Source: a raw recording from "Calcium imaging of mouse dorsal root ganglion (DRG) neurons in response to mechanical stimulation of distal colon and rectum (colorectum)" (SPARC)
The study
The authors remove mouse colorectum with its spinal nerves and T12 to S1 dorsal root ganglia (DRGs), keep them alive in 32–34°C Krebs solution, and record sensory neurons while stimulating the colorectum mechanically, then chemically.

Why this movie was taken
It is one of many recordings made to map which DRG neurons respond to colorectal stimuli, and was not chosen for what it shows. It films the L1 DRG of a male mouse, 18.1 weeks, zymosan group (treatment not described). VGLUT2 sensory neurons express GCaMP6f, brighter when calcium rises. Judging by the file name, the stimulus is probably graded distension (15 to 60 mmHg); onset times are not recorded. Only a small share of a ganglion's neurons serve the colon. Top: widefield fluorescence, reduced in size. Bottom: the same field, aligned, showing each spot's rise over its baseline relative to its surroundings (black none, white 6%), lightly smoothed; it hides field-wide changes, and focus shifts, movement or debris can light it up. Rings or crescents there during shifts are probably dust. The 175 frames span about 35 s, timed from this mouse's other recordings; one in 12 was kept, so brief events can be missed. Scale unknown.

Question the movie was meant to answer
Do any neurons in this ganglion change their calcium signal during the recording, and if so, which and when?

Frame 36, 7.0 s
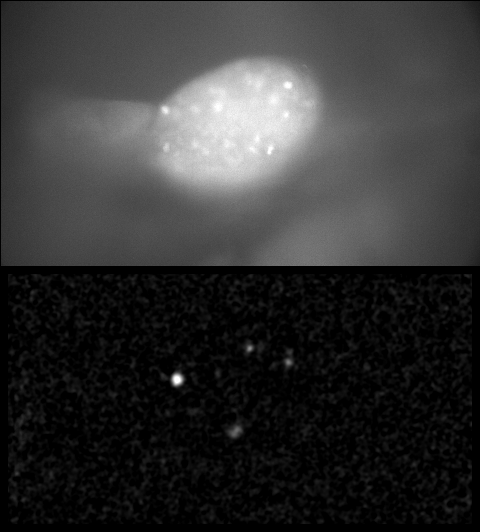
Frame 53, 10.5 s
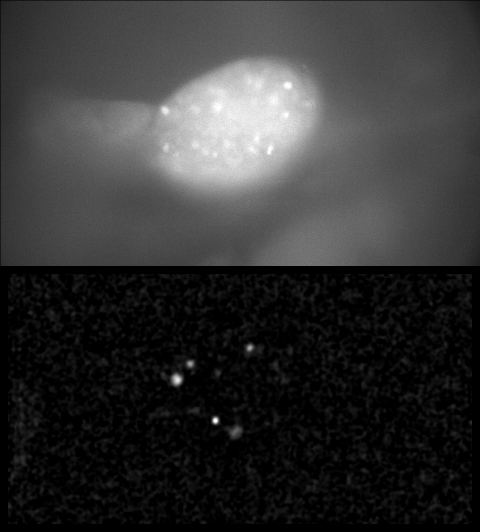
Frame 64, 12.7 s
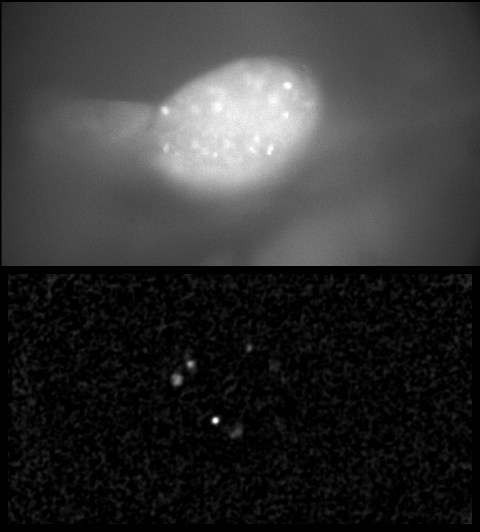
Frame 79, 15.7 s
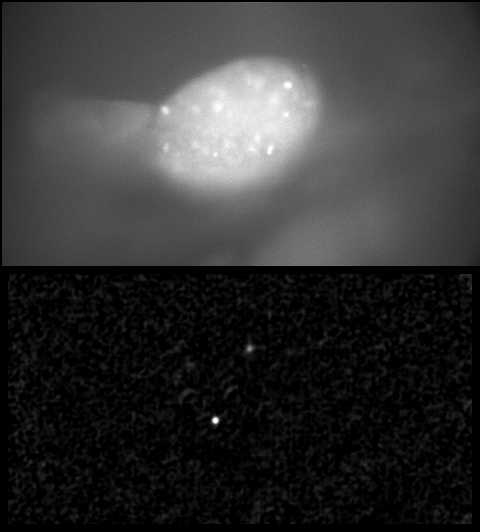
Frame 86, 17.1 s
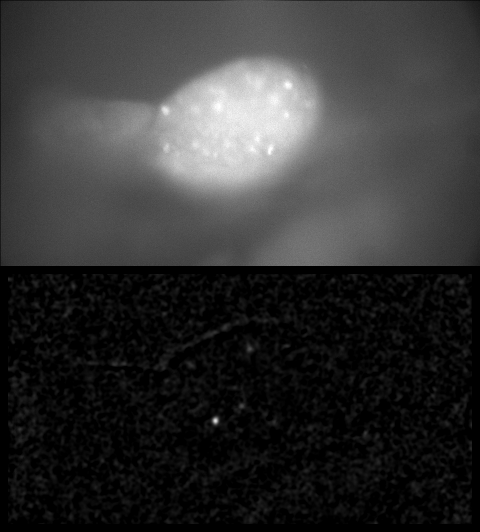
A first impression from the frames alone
Four growing displacements about 6.4 s apart provide an internal stimulus clock. Seen and recorded in the notes: shifts at about 6.0 to 10.5, 12.5 to 17.1, 18.7 to 23.5 and 25.3 to 30.2 s, growing in size. The dust marks are absent at 18.7 and 25.1 s, just as a shift starts, and at 23.5 s as one ends, with the opposite orientation between shifts, so some transitions take more than one frame. Inference: graded pressure steps pull the ganglion through its nerves, so movement could recover missing onset times. It also means the neurons themselves are tugged, so direct traction on axons could excite them without colonic stretch.

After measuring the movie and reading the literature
Ganglion shifts mark each gut pressure step
In four of four inflation recordings the nerve ganglion attached to the bowel shifts four times, by growing amounts, as the authors already report; the shifts could date the pressure steps, but this is untested against a pressure log, and no cell brightened clearly at every step.

Two decisive tests cannot be run: there is no pressure log and no recording with the nerve pulled while the bowel is undistended. What follows is correlation.

Seen: when the bowel is probably being inflated, the attached ganglion is carried sideways four times, by about 1.9, 2.7, 4.9 and 8.7 reduced pixels (x and y combined). The deposited file is already motion-corrected, its black borders record the correction, and sensor dust gives the same shifts independently. Excerpting one frame in 12 could hide brief events but not create plateaus over 20 frames long. The reversed crescents between steps are probably a product of the lower panel's baseline; there is no rebound.

Four growing shifts occur in 4 of 4 distension movies from two mice, and no plateaus in 2 shear movies, though shear also jitters the tissue slightly. Returns fall on the same four frames in two recordings of this ganglion and keep the same spacing in a third, 32.6 frames, or 6.5 s at 60 fps. Plateaus of up to 25 frames match the published 5-s step. Movement can therefore probably supply the missing stimulus times. The returns are the better mark: onsets are irregular, Lyr3 has extra movements, and S1 does not return to zero.

Untested: what pulls. Trunk and neighbouring tissue move almost rigidly with the ganglion, so a tug along its nerve is not separated from movement of the whole preparation. A small vertical strain, about 0.7-0.95% at the last step, survives removal of dust, against my first suspicion; its cause is unknown.

Strong traction-driven firing finds no support. Across main, Lyr1 and S1, 0 of 236 bright spots rose by about 1.5% at all four steps, and 0 of 109 away from dust did so at any step. The main movie's active cells brighten at one step or at unrelated times: (289,74) rises at 20.1 s, dims through the largest shift and rises again at 34.0 s with none. Against this reading, weak tracking of displacement appears in 3 of 32, 1 of 21 and 22 of 56 clean spots, with rises of at most 1.4%; focus or registration could cause it, but a small neural signal is not excluded. Some square last-step signals in Lyr1 lie on dust rings shared with the other mouse.

The nearest paper opened, PMC7991386, is the source: it reports movement of over 30 um, up to 50 um at 60 mmHg, plots every frame's shift in Fig. 3C by its caption, and treats it as an artefact. What is left as new is a bookkeeping use. Low biological interest.

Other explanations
1) Traction excites neurons, about 6%. Against: in main, Lyr1 and S1, 0 of 236 bright spots rose by about 1.5% or more at all four steps and 2 of 236 did so at two or more; away from dust, 0 of 109 did so at any step. The active cells do not scale with displacement: (289,74) -0.4, 0.2, 4.1, -6.0%; (215,154) 1.6, 3.6, -1.1, -0.1%; (249,82) 2.9, 0, -1.1, -0.7%; r from -0.63 to 0.30 in the 7 spots first tested. (289,74) rises at 20.1 s, falls through the largest shift and rises at 34.0 s with none; (288,96) rises at 2.0 s, before any shift. For: strain survives dust removal; weak tracking (r above 0.5 and above a shifted-time null) occurs in 3 of 32 clean spots in main (at most 1.3%), 1 of 21 in Lyr1 and 22 of 56 in S1 (at most 1.4%). Small focus, registration or undetected dust changes could also make these; not separable here.
2) Camera or microscope shift, or registration error, about 5%: sensor dust moves relative to tissue by the applied shift, program-timed, no plateaus in shear. A pressure-linked chamber movement is not excluded.
3) Spontaneous colon contraction, about 3% for the four steps; plausible for Lyr3's extra movement.
4) Square step-4 signals are responding cells: unlikely at (270,150), (232,125), (188,127), (229,115) in Lyr1, which lie on dust rings; the same pattern occurs in another mouse at zero offset (r = 0.66; background 99th percentile 0.12). Other step-4 rises near dust in Lyr1 (6 of 40 spots) are not individually resolved.

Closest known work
PMC7991386 (opened): nearest. Same preparation, protocol, reporter and movement, corrected as artefact. Left as new: only the reuse of shifts to date steps in files without times, plus a sub-1% strain of unknown cause. PMC6513768 (opened in passages): same group and 5-s steps in lumbosacral DRG; says movement must stay within a few microns and used valve control to limit it. PMC3791392 (search entry only): stretch-activated endings in mouse colon with ganglia removed. Searches for movement-inferred stimulus timing and for traction excitation found nothing closer.

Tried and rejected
Rebound between steps: not seen in main. Ganglion moving alone: rejected. My idea that the strain was only a dust bias: not supported, it survives masking and division by another mouse's dust pattern; tilt or focus remains possible. My statement that cells never track displacement: narrowed, since r above 0.5 occurs in 26 of 109 clean spots with rises of at most 1.4%. My statement that shear does not move the tissue: narrowed to no plateaus. The a check dust tracker failed its control in main (mean about 2 px after step 4, where it should be 0), so its shear values are only qualitative. A check traces used a vertical offset wrong by 8 px and are replaced by a check. Half-height onsets in Lyr3 and the first S1 return (frame 52, against about 48 in the edge trace) are unreliable. 'Near dust' is a broad label that also catches genuinely active cells such as (215,154).
Could processing have made it? The one-in-12 excerpt limits timing to 0.2 s and can hide brief events but cannot make plateaus over 20 frames long. The borders come from the authors' registration; sensor dust confirms the same shifts independently. The lower panel's baseline and smoothing can make crescents and square signals, so traces used the upper panel. No projection or averaging is described. Absolute size not measured.

